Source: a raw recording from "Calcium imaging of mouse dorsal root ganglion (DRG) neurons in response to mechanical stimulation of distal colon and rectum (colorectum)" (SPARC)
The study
The authors take out mouse colorectum with its spinal nerves and T12 to S1 DRGs still attached, keep them in Krebs solution at 32–34°C, and record neurons during mechanical stimulation of the colorectum (distension, mucosal shear) and then chemical stimulation, to characterize their sensitivities and locations.

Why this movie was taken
It is one of many routine recordings across ganglia, focal layers and stimuli, not chosen for its content, and may be uneventful. It shows the L6 DRG of a male mouse, 14.5 weeks, saline group. VGLUT2 sensory neurons express GCaMP6f (brighter when calcium rises); widefield. Only a small share of a ganglion's neurons serve the colon. The stimulus, inferred from the file name, is probably graded distension (steps from 15 to 60 mmHg); onset times are not recorded. Top: fluorescence as deposited, reduced in size. Bottom: same field, aligned, rise over baseline relative to surroundings (black none, white 5%), lightly smoothed in space and time; it hides whole-field changes, and focus shifts, movement, debris or dust (rings, crescents) can light it up. 172 frames, 0 to 39.9 s, about 0.23 s apart; one frame in 14 kept, so brief events can be missed. Scale not recorded; the record's frame rate does not fit this file, so timing is uncertain.

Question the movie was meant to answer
Do any neurons in this ganglion change their calcium signal during the recording, and if so which, when and for how long?

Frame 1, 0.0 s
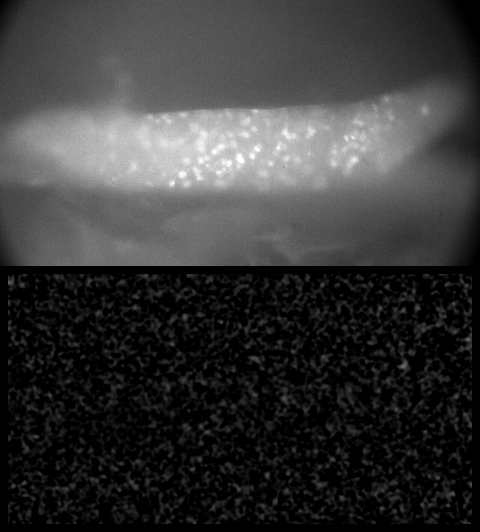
The L6 ganglion houses the cell bodies of sensory neurons, each with one axon that splits into a branch to the periphery and a branch to the spinal cord. Stretch of the colorectal wall opens mechanosensitive channels in the endings of colonic afferents. The resulting spikes run toward the cord and can also invade the soma, where voltage-gated calcium channels open. Calcium entering there binds GCaMP6f, so a soma that brightens and then fades over a second or so reports a burst of firing. Graded distension, if that is the stimulus here, should recruit low-threshold afferents first and others at higher pressure. Few of these neurons should respond, since most L6 afferents serve other targets.

At the start the ganglion looks quiet. Many VGLUT2 somata glow at rest, crowded mid-ganglion and in a second cluster toward one tapering end, probably with axon bundles between. Their unequal brightness probably reflects indicator level, resting calcium and depth, so a bright cell is not necessarily an active one. The change map shows only noise-like speckle; one faint spot near the ganglion's margin, by the second cluster, is too weak and too close to an edge to call a response. The neurons elsewhere sit near baseline.

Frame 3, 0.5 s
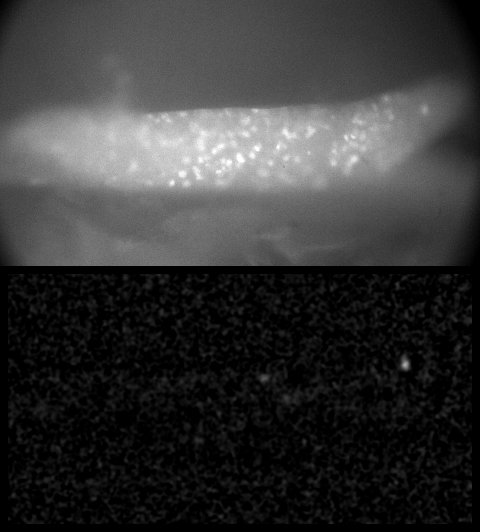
One cell near the ganglion's margin, just beyond the second cluster, is probably taking in calcium. The faint spot I set aside at the start lies here and has strengthened in each successive frame, so it was probably the foot of this rise. It is compact and roughly soma-sized, and the neighbouring margin stays dark, which favours a neuron over the whole edge shifting. No bright resting soma stands out there, so the cell may be dim or deep, and local movement or debris is not excluded. A climb over about half a second would fit calcium building up during a train of spikes, although smoothing blurs its onset.

Two weaker spots, one near the mid-ganglion margin and one among the bright somata just inside it, are still tentative. The other neurons stay near baseline. With stimulus onset unknown, this activity could be evoked or spontaneous.

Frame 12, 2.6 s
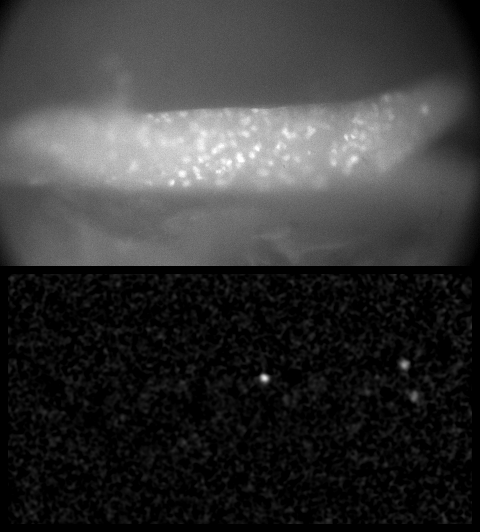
A second neuron, at the mid-ganglion margin, has joined the first. Its spot was tentative at 0.5 s but rises steeply by 0.9 s, is near its brightest by 1.2–1.6 s and stays strong to 2.6 s, dimming by roughly a fifth. Its own fluorescence rises by about 8%, in one compact place while the margin around it stays dark, which favours calcium entry into one soma over tissue movement. GCaMP6f in colorectal DRG somata usually needs 1–2 s to return to baseline after a spike (PMC6513768), so a signal this strong after more than a second suggests continued firing, although slow calcium clearance from the soma could also prolong it.

The first cell passes its peak around 0.7–0.9 s and declines only slowly, so its firing has probably slackened rather than stopped. A third, weaker spot deeper in the tapering end flickers faintly near 0.9 s and climbs from about 2 s to 2.6 s, possibly another neuron starting up. A weak mid-ganglion spot comes and goes between 0.7 and 2.1 s, while the tentative spot noted at 0.5 s stays near noise. Such staggered onsets would fit afferents with different thresholds, but also independent spontaneous activity.

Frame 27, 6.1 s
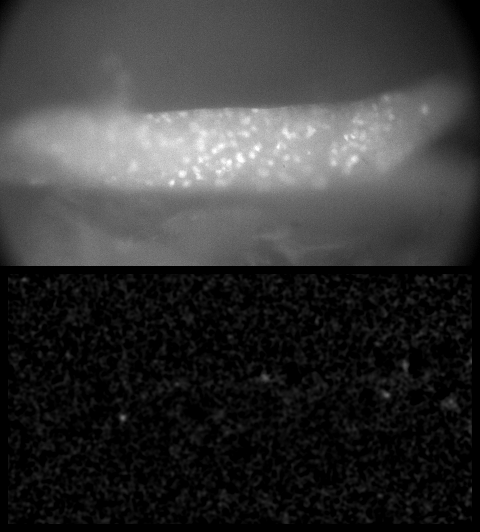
The two longest-responding neurons are returning toward baseline together, after being active for several seconds. Both had sagged and recovered in the meantime: the first is lowest near 3.0 s and peaks again at 4.9 s, and the mid-ganglion-margin neuron drops to a little over half by 3.5 s and peaks again at 5.1 s. That suggests renewed firing in both rather than a steady decline. Both then dim clearly by 5.6 s and are faint by 6.1 s. With spikes slowed or stopped, pumps and exchangers could clear the calcium. The third cell gave a shorter response, strongest around 3.3–3.5 s and gone by 4.9 s.

The whole ganglion slips slightly at 5.1 s, just as the joint fall begins, so a shared pull on the tissue may have ended then. The slip is the same in mid-ganglion and tapering end and far smaller than a soma, so it does not by itself explain the dimming, although the first spot stretches beside a dark patch and a diffuse glow beyond the tapering end's edge is unlikely to be a soma.

A weak, compact spot in the blurred opposite end strengthens from about 2 s and persists, possibly a deep neuron. Two more in the mid-ganglion peak near 5 s and then fade. Between the second cluster and the third cell, a new compact spot rises from 5.8 s to 6.1 s while the others fall, so another neuron may be starting on its own schedule.

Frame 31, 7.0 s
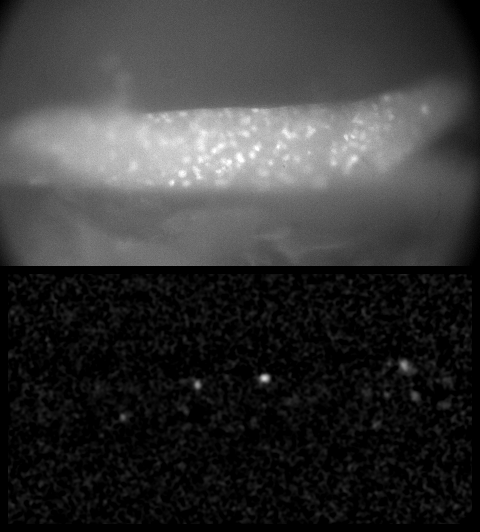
The two main neurons are taking in calcium again after a short lull, and weaker ones rise with them. The mid-ganglion-margin neuron stays faint through 6.5 s, then brightens steeply by 6.8 s and further by 7.0 s, as expected if a new burst of spikes reached its soma. The first cell climbs over the same interval, less steeply. A compact spot farther along the mid-ganglion, toward the blurred end, is weak at 6.8 s and clear at 7.0 s; it was also active near 5 s, so it is probably resuming. The third cell resumes from 6.5 s.

The whole ganglion jumps by a small fraction of a soma's width at 6.5 s, just before these cells brighten. Something has probably tugged the attached tissue, as renewed stretch of the bowel wall would, so the near-joint rise looks like a shared mechanical drive more than chance overlap. The jump is uniform and slight, and would not by itself brighten a few separate somata; the dark patches beside the tapering-end cells do shrink, so movement may add to the signal there.

The spot between the second cluster and the third cell peaks at 6.3 s and is weaker but still visible at 7.0 s. The possible deep neuron in the blurred end persists but dims slightly.

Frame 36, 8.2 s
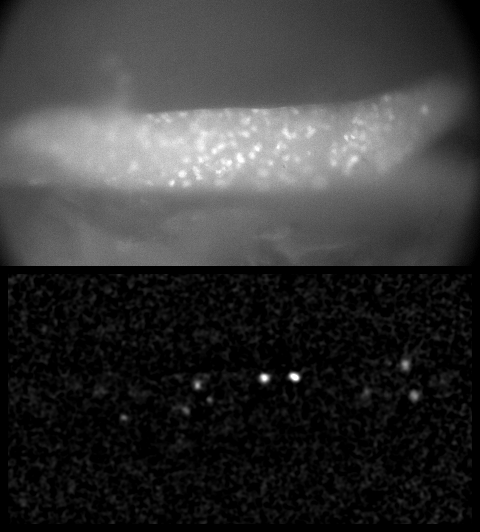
A new neuron has been recruited on the mid-ganglion margin, between the earlier margin neuron and the second cluster. It is at baseline at 7.0 s, faint at 7.2 s, climbs steeply to 7.7 s and is still strong at 8.2 s. A soma in the same place also looks brighter in the raw fluorescence, so calcium entry during a spike train is more likely than movement. It starts about half a second after its neighbour resumed and was not noted in the earlier episode. That would fit a higher-threshold afferent reached as wall tension grew, though independent firing remains possible.

The neighbour stays strongly elevated, probably still firing. The first cell dims slightly after about 7.5 s, while the tapering-end cell strengthens and holds, so these neurons do not share one time course, which argues against a simple shift. A weak second-cluster spot comes and goes between 7.2 and 7.9 s. Two faint spots also appear beside the active cell farther along the mid-ganglion, still tentative.

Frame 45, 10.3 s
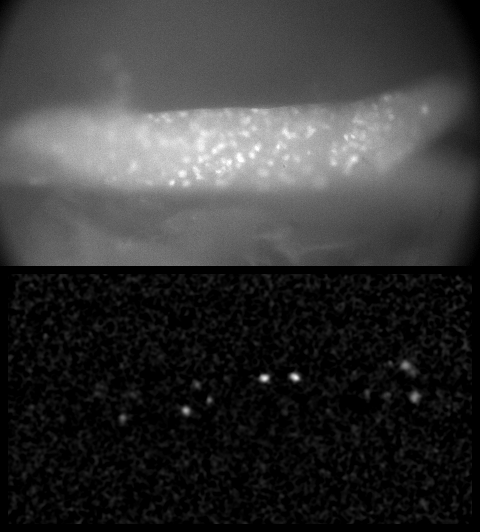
The margin pair stays active while recruitment shifts among the weaker cells. Both neurons remain strongly elevated through 10.3 s and dim only gradually. For the recently recruited one, that is over two seconds of raised calcium. GCaMP6f would usually have faded after a brief burst, so both are probably still firing at a slowly falling rate, as a partly adapting afferent would under held stretch. Slow calcium clearance could also contribute.

Deeper in the mid-ganglion, one of the two tentative spots now looks like a neuron: it strengthens by about 8.9 s and stays compact to 10.3 s. The nearby cell that rose at 7.0 s fades over the same period, so these two do not share one time course, which argues against a local focus shift. The other tentative spot persists weakly, as does the possible deep neuron.

In the tapering end, the third cell holds steady. The first dims and its spot spreads to one side from 9.3 s; with dark patches returning nearby, movement probably contributes there.

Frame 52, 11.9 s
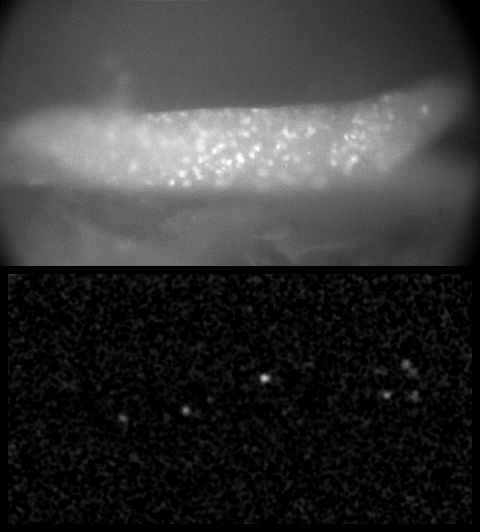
The neuron recruited at about 7.2 s has slowed or stopped firing, while its margin neighbour carries on. Its spot is still strong at 10.5 s, dimmer by 10.7 s, faint by 11.2 s and lost in the change map by 11.4 s. The soma itself fades more gradually: its fluorescence, 15% above rest near 8.4 s, is still about 12% above at 10.5 s, 6% at 11.4 s and 4% at 11.9 s. A tail of that length is about what GCaMP6f leaves in these somata when spikes stop (1–2 s, PMC6513768), so firing probably tapered over the plateau and ceased near 10.5 s. The neighbour holds steady as this happens and dims modestly only by 11.9 s, so movement of the margin is unlikely. A higher-threshold afferent that starts later and stops earlier would fit falling wall tension, but faster adaptation or independent firing would too.

In the tapering end, the first and third cells weaken by 11.9 s. The compact spot between the third cell and the second cluster returns at 11.4 s and persists. It has flickered in this place before, near 6.3, 7.5 and 10 s, so a neuron firing intermittently now seems likely. The mid-ganglion neuron dims late, while the possible deep neuron persists weakly.

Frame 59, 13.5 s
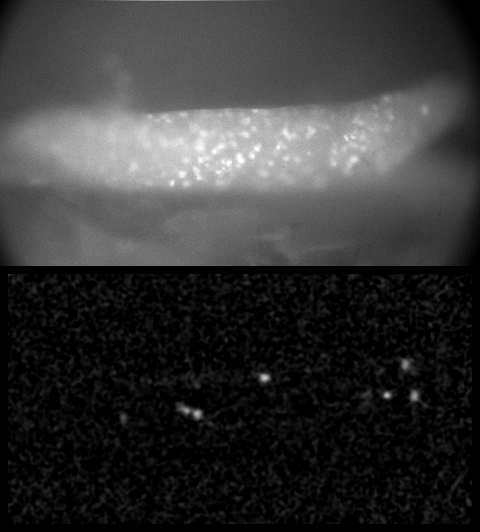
The main neurons pass through a second lull and then take in calcium again. The mid-ganglion-margin neuron dims to a faint but visible level by 12.6–13.1 s, then climbs to 13.5 s. The first cell follows a similar course, and the third drops into the noise before returning at 13.3 s. This repeats the lull and rebound near 6.5 s. Again the whole ganglion jumps slightly, at 13.1–13.3 s, just as the cells brighten, so a recurring mechanical drive is likely. The jump is in the opposite direction from the one at 6.5 s, yet the same somata brighten both times, so displacement alone does not make the signal.

The cell between the third cell and the second cluster stays compact and strengthens through the others' lull to 13.1 s, then eases slightly. Its separate course suggests another input or independent firing, and a simple loss of focus does not explain it.

In the mid-ganglion, the earlier active cell fades by 12.4 s. An elongated patch then appears from 13.1 s and resolves into adjoining spots by 13.5 s. One lies where that cell was and is probably the same neuron firing again; the other, only faintly visible since about 10.5 s, is probably a neighbour now recruited more strongly. The neuron recruited at 7.2 s stays quiet in the change map.

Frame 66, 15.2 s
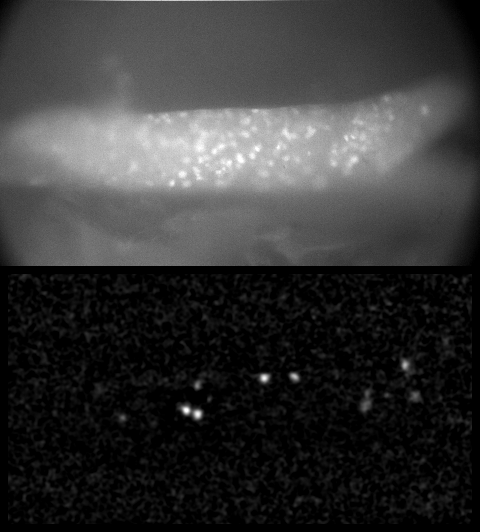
The neuron recruited at 7.2 s is firing again, and again it follows its margin neighbour. It is faint at 14.5 s and climbs to a strong signal by 14.9–15.2 s, while the neighbour, already rising by 13.5 s, peaks near 14.5 s and holds. In the somata's own fluorescence the lag at half-rise is about half a second, close to that in the previous episode. The same order and a similar lag in two episodes fit a shared drive, such as rising wall tension, reaching a lower-threshold afferent first, though two episodes could still coincide by chance. The later neuron rises only about two-thirds as far as before, while its neighbour does not weaken.

In the mid-ganglion, the streak I was wary of resolves into two compact, strengthening, roughly soma-sized spots, so two adjoining neurons now seem likelier than movement. A weaker spot nearby has been active again since 13.5 s.

The cell between the third cell and the second cluster weakens steadily after 14.0 s, and the third weakens while the first holds, so their firing is probably slackening independently. An irregular patch in the second cluster persists from 13.8 s; its shape leaves overlapping deep somata, focus or movement possible.

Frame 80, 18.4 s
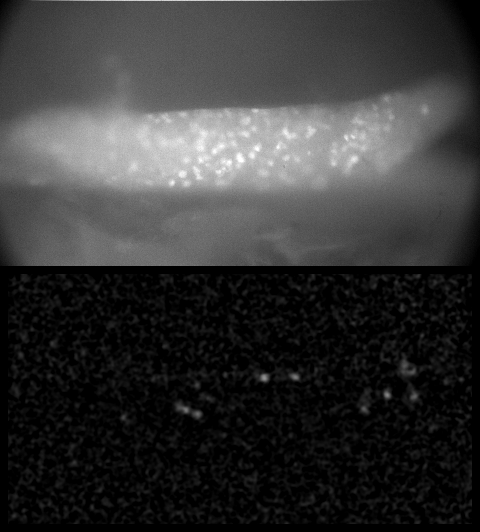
The active neurons hold raised calcium for about three more seconds, then begin a third lull together. The margin pair stays strong to 18.0 s, the lower-threshold member easing from about 17.3 s, so both were probably still firing. Both then drop clearly by 18.4 s, as do the two adjoining mid-ganglion neurons, which had been fading gradually since about 15.6 s.

Earlier lulls fell near 6.5 and 12.6 s, so a drive recurring about every six seconds becomes more plausible. It could be stepped or repeated stretch of the bowel, or colonic contraction. Movement alone is a weaker rival: the ganglion jumped in opposite directions at the two earlier rebounds, and it creeps back by much less than a soma's width here, with its resting somata staying equally sharp.

The cell between the third cell and the second cluster again does the opposite, climbing from about 17.3 s and compact at 18.4 s. With sharpness steady, firing on its own schedule fits better than a focus change that dims some somata while bringing another into view. The first cell's spot, now broken into a ring, is less secure. Staggered onsets in the margin pair still favour real firing there. The second-cluster patch remains irregular and unresolved.

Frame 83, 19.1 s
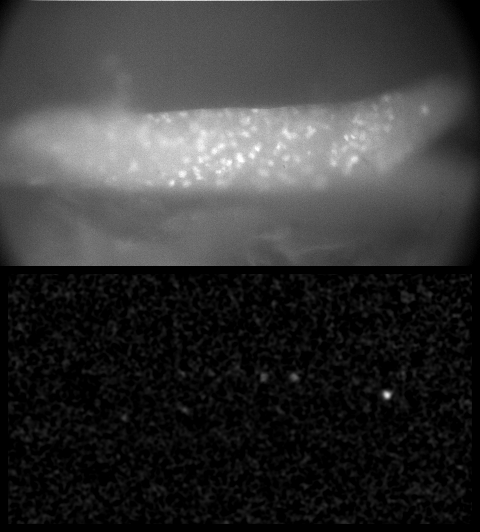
The third lull deepens while the cell between the third cell and the second cluster climbs steadily to its strongest signal so far, the only strong one left. Its spot stays compact and roughly soma-sized, and its fluorescence is up by roughly a twelfth, so calcium entry during a spike train is likely. DRG somata have little direct synaptic contact, so the others are unlikely to be inhibiting it; its ending may instead sense another phase of the same movement, such as wall relaxation, or it may fire spontaneously. A shift in focus is a weaker rival, because the resting somata of the mid-ganglion and tapering end keep their sharpness as the first cell's ring, the third cell and the irregular second-cluster patch all vanish.

The margin pair dims gradually, as expected if calcium is being cleared while spiking slows. The earlier-recruited neuron falls faster in the change map and is now no brighter than its partner, whose soma remains well above its starting fluorescence. Near 11 s the later-recruited one stopped first, so my simple reading of falling tension crossing two fixed thresholds is weakened; adaptation or lingering firing may matter more. The two mid-ganglion neurons fade almost to noise.

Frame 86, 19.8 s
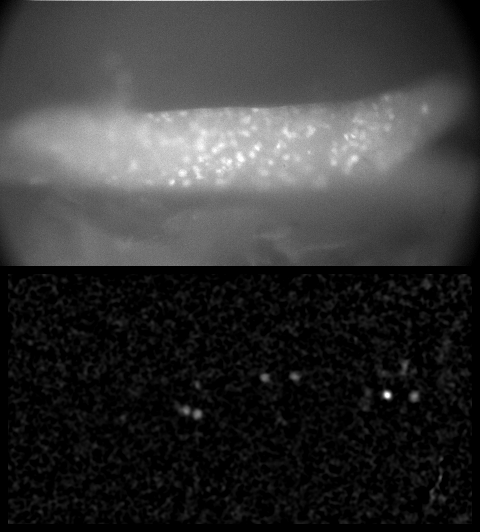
The third lull is ending, and several neurons are probably taking in calcium again. Through 19.6 s the margin pair stays faint, and the two adjoining mid-ganglion neurons and the third cell stay weak or near noise. By 19.8 s the mid-ganglion pair and the third cell are clear, compact spots, and both margin neurons brighten slightly. Earlier rebounds came near 6.8 and 13.3 s, so this third one strengthens the case for a drive recurring about every 6.5 s.

The whole ganglion jumps again at 19.6 s, the third time a slight jump has come just before or with a rebound, and a thread outside the ganglion and the irregular second-cluster patch light up around the same moment. A pull on the attached tissue, such as a step of bowel distension, would account for both the jump and the firing. The jump reverses direction between episodes while the same compact somata brighten, so calcium entry, not displacement, best explains those; the patch and the weak, elongated signal near the first cell remain open to movement.

The cell between the third cell and the second cluster stays very bright as the others come back. It is therefore not simply traded against them by one focus shift, which favours sustained firing.

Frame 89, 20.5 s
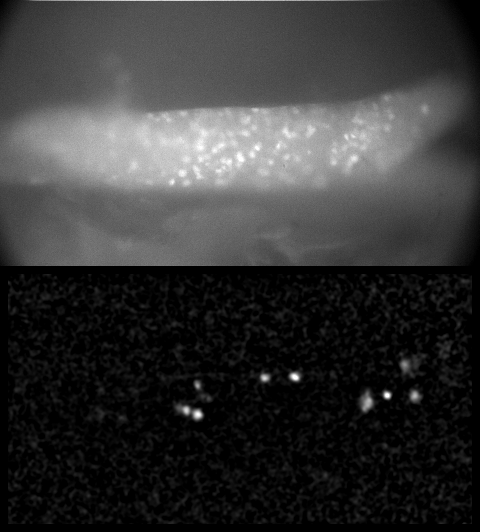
The third rebound is now under way: both margin neurons and the adjoining mid-ganglion pair keep taking in calcium, climbing steadily from 19.8 to 20.5 s, as renewed spike trains would produce. A compact spot near the mid-ganglion pair also strengthens; it rose in earlier episodes too, so a known neuron is probably resuming. The later-recruited margin neuron overtakes its partner in the change map by 20.5 s, but it starts from a soma still several per cent brighter than at the outset and is still climbing steeply when its partner levels off. Its lag has therefore not vanished, and a higher threshold remains possible alongside incomplete recovery from the last episode.

The cell between the third cell and the second cluster is past its peak and dims modestly as the others rise. Its opposite phase therefore partly returns, with a delay, and a different input or its own firing rhythm could explain it.

The irregular second-cluster patch grows about sixfold, to one of the stronger signals, and the first cell's spot stays diffuse. The patch rises with the compact cells and could be several deep, overlapping somata, although movement may contribute to both. The thread outside the ganglion vanishes within half a second while the neuronal signals persist. It lit up as the ganglion jumped at 19.6 s, so it was probably something outside displaced by the same tug.

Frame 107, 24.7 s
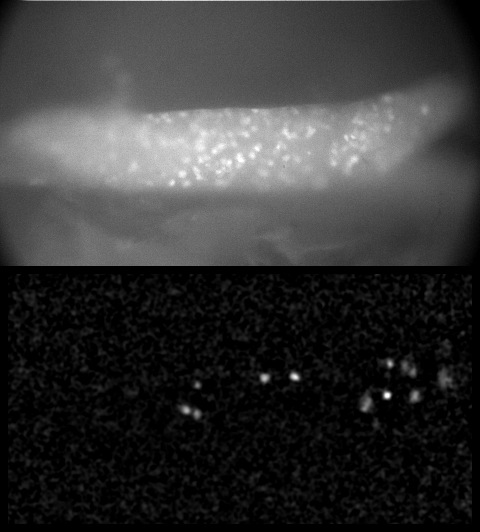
The fourth active phase holds for nearly five seconds, and the margin pair are probably still firing up to its last moments. The later-recruited one peaks near 21.2 s and eases slowly, as an adapting afferent would, while its partner barely changes. The irregular second-cluster patch follows the same pattern, strongest near 21 s and then declining. The two adjoining mid-ganglion neurons separate: one stays strong to 23.3 s and then weakens, leaving the other the brighter, so spiking probably slackens in one first.

The ganglion creeps steadily in one direction through this phase, then snaps back at 24.5–24.7 s, the largest movement so far. A held pull that is suddenly released would look like this, about five seconds after the jump at 19.6 s that opened the phase.

The cell between the third cell and the second cluster dims by 21.2 s, brightens briefly at 21.9 s, then climbs again from about 23.6 s while the margin pair remain high. It is therefore not simply in opposite phase, which weakens the wall-relaxation idea and favours its own input or independent firing.

A compact spot in the tapering end, beside the first cell, is faint from about 22.6 s and clear by 24.7 s, so another neuron may be starting. The first cell's signal splits and a broad glow grows near the tip as the ganglion creeps, so movement keeps those tentative.

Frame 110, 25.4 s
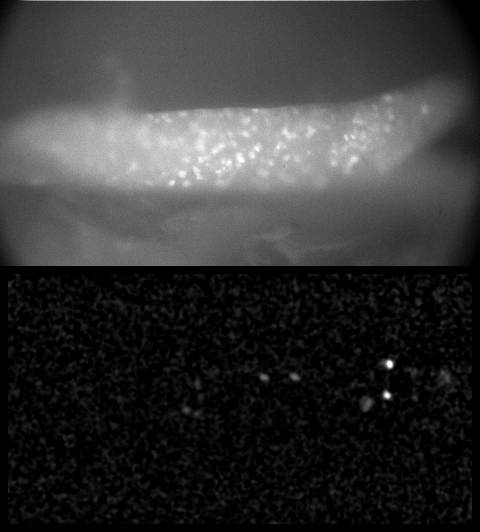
A fourth lull is beginning, and most of the active neurons are probably slowing or stopping their firing. The margin pair dims together from about 25.0 s and is weak but visible at 25.4 s, while the adjoining mid-ganglion neurons and the first and third cells fade toward noise. The fall follows within half a second of the ganglion's snap back at 24.5–24.7 s, as expected if a pull on the tissue was released and stretch-sensitive endings fell silent. Earlier lulls fell near 6.5, 12.6 and 19 s, so a mechanical drive recurring about every 6.3 s is now well supported.

The new cell beside the first cell does the reverse, climbing steadily to become one of the two strongest signals. The cell between the third cell and the second cluster stays very bright, easing only slightly. It has now been high around three lulls, so I discounted its opposite phase too quickly. Both could be afferents sensing another phase of wall movement, such as the release. Both overlie somata already visible at rest, so sharpening by the snap back needs considering. But the new cell goes on brightening for most of a second after the ganglion has come to rest, and bright resting somata close by do not change, so calcium entry fits better.

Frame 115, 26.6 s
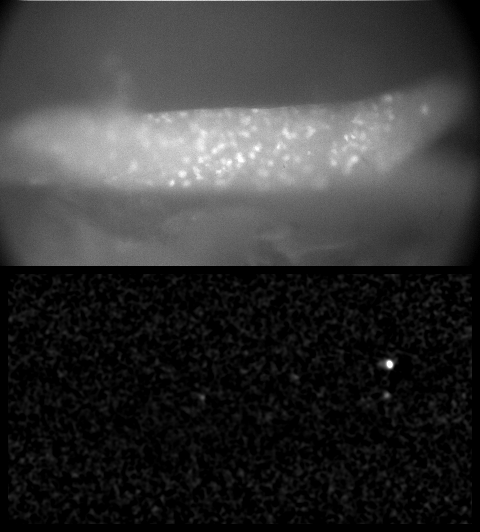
The fourth lull deepens until only the new cell beside the first cell stays strong, so most of the neurons that had been active have probably slowed or stopped firing. In the margin pair, calcium falls gradually, and the earlier-recruited neuron reaches the noise by about 26.4 s. Its partner remains just visible in the change map, and its soma is still about 7% brighter than at the outset, against a peak of about 18%, so its calcium has not fully recovered. The earlier-recruited one also fell faster in the third lull, which could reflect stronger adaptation, faster clearance, or lingering firing in its partner.

The cell between the third cell and the second cluster loses most of its signal over a little more than a second, as expected if spiking slackens and calcium is cleared. The new cell holds throughout, so the two are not following one phase of wall movement, as I had suggested. A single focus shift also explains this split less well, although the dark patch beside the new cell leaves some movement possible.

The irregular second-cluster patch fades with the lull. A weak, compact spot in the mid-ganglion persists from 25.9 s, still tentative.

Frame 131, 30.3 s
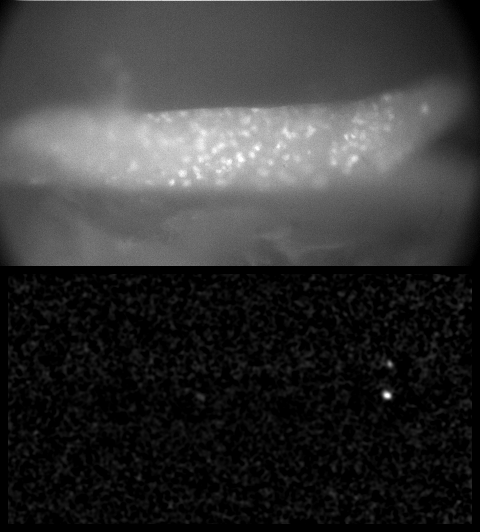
The rhythmic drive has probably stopped: the earlier-recruited margin neuron, the mid-ganglion pair and the first and third cells all stay near noise to 30.3 s, and the ganglion makes no further jump. Earlier rebounds came within about a second of each lull, so the next was due near 26.5 s. Four active phases of about five seconds, opened or closed by slight tugs on the ganglion and followed by silence, match the distension protocol published for this preparation: steps of 15, 30, 45 and 60 mmHg, 5 s each (PMC6513768). Colonic contraction is a weaker source, since the bath in that protocol contains nifedipine, which relaxes gut muscle. The later-recruited margin neuron flickers weakly and its soma stays about 6% above its first level, so it may still fire at a low rate.

Two tapering-end neurons remain active. The cell beside the first stays very bright to about 28.2 s, then fades to weak by 30.3 s, as clearing calcium would after firing ends. Its soma also dims in the raw fluorescence. Having started as the fourth phase ended, it could be an afterdischarge, a response to release, or unrelated firing. The cell between the third cell and the second cluster recovers by 27.8 s, dips at 29.2 s, then becomes the strongest at 30.3 s. Continuing without the others suggests its own spontaneous firing. The weak mid-ganglion spot persists, unresolved.

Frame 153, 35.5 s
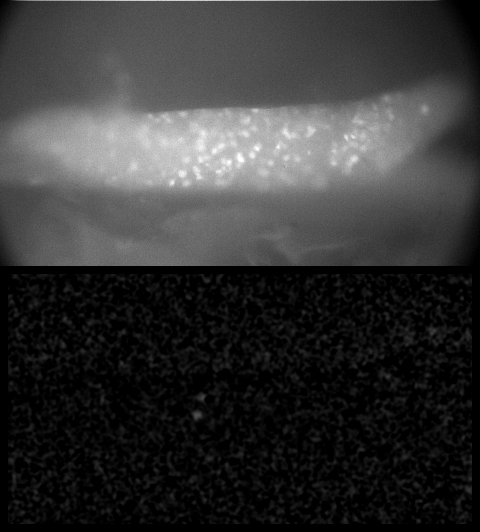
The ganglion is now nearly silent, because the last two strongly active tapering-end neurons have stopped firing, or nearly so. The cell between the third cell and the second cluster peaks at 30.6 s and dims in steps, with a brief recovery near 32.2 s; it is still clear at 32.9 s, close to noise by 33.8 s and gone by about 35 s. GCaMP6f in these somata usually recovers within 1–2 s (PMC6513768), so a decline of about four seconds suggests spiking that slowed gradually, although slower clearance in this cell could also stretch it. The cell beside the first is almost gone by 32.0 s, with a faint return near 33.1–33.6 s.

The earlier-recruited margin neuron stays at baseline, now about nine seconds after the missed rebound, which strengthens the case that the shared drive ended. Its later-recruited partner does not: a weak spot at its place is visible from 31.0 to 34.3 s, and its soma has stayed above its starting fluorescence, so it is probably still firing sparsely without the drive.

In the mid-ganglion, the persistent weak spot continues unchanged to 35.5 s. A second appears beside it at 32.9 s, fades and returns at 35.0–35.5 s. It lies at the right place for one of the adjoining pair, the one that weakened first in the fourth phase, which is probably firing sporadically again.

